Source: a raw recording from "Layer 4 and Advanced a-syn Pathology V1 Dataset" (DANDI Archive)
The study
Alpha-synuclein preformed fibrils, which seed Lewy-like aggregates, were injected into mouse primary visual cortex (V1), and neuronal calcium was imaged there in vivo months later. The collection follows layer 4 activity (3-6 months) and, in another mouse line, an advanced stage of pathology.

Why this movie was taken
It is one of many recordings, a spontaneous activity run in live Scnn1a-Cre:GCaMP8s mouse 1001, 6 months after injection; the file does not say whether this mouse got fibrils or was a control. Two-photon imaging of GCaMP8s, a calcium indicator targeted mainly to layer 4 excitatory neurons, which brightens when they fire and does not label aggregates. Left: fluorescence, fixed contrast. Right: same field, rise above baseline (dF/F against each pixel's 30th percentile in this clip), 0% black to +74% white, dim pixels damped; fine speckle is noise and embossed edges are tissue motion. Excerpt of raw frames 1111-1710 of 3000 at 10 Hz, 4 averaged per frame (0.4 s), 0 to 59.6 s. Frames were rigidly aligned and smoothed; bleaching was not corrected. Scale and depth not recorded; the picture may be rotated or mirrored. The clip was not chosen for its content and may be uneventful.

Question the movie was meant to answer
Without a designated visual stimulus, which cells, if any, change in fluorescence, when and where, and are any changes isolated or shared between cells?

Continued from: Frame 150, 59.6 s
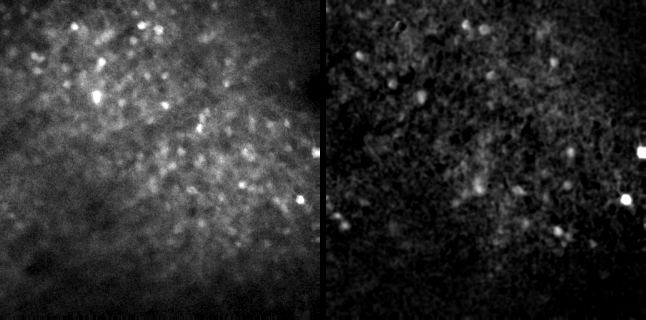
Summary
Layer 4 excitatory neurons receive thalamic and local input and pass excitation on, largely to layer 2/3. Their spikes admit calcium, which GCaMP8s reports, though 0.4 s frames cannot resolve single spikes. Activity was sparse and its membership kept changing. A neighbouring pair was active at 0 s and then diverged: one stayed near its maximum to 11.2 s while the other weakened. The bright far-end soma was strongly raised at 24.0 to 27.2 s, and a different far-end neuron from 36.0 s. Several cells rose together around 38.4 s and outlasted the diffuse signal at 39.6 s. A second broad activation at 51.2 to 52.4 s included the brightest mid-band soma, and from 55.2 s a broad bright body in the far-end half was the strongest riser.

Brief rises of roughly 10 to 20% across somata and neuropil recurred throughout. Some came with tissue movement, but over the whole clip their size was unrelated to sideways displacement, and several of the clearest (16.4, 19.6, 30.4, 33.2 and 34.4 s) occurred with the tissue almost still.

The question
The movie answers this partly. It shows clearly that scattered neurons change without a designated stimulus, mostly on separate schedules and for anything from under a second to many seconds. Frames at 0.0, 24.0, 36.8, 51.2 and 59.6 s show different active sets, and those at 24.0 and 36.8 s show strong somata against fading or nearly quiet neuropil.

Some changes are shared. Of about seventy active somata followed, 17 were raised together at 39.2 s and 18 at 51.6 to 52.0 s, more than independent schedules predict. The first is the better case, because cells stayed raised after diffuse signal and movement edges faded; movement accompanied the second. Field-wide rises are probably largely neuropil calcium: ordinary somata brightened less than the tissue between them, unlike a plain change in illumination, and other runs and mice in this dataset fluctuate similarly. In layer 2/3 of mouse V1, neuropil signals are likewise coherent over at least 200 micrometres (PMC5519560). Change of focus depth was not measured, so some contribution remains possible. Aggregates are unlabelled and treatment is unknown, so no effect of pathology can be inferred.

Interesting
1. Several somata stayed raised for seconds, longer than a typical single GCaMP8s transient. Repeated spiking is likely; slow calcium extrusion or altered buffering is possible. I am fairly sure of the duration, unsure of the cause. Targeted electrical recording during imaging would separate these, and staining for aggregates afterwards would test a link with pathology.

2. Neighbouring neurons diverged but could also act together. The pair parted by 14.0 s, brightened jointly at 49.2 s, and one member fired strongly at 59.6 s without its partner. They may share some inputs and not others, or differ in excitability. I am confident of the divergence, less so of its meaning. Longer recordings with visual tuning maps could test whether similarly tuned cells fire together.

3. Diffuse rises recurred within seconds, and after some a subset of somata kept its calcium. Arousal may excite neuropil and recruit selected cells, with body movement sometimes shifting the tissue as well. Confidence is moderate that the rises are mostly not sideways movement, low for arousal as their cause. Running and pupil tracking, a calcium-insensitive reference fluorophore and volumetric imaging would separate calcium from focus.

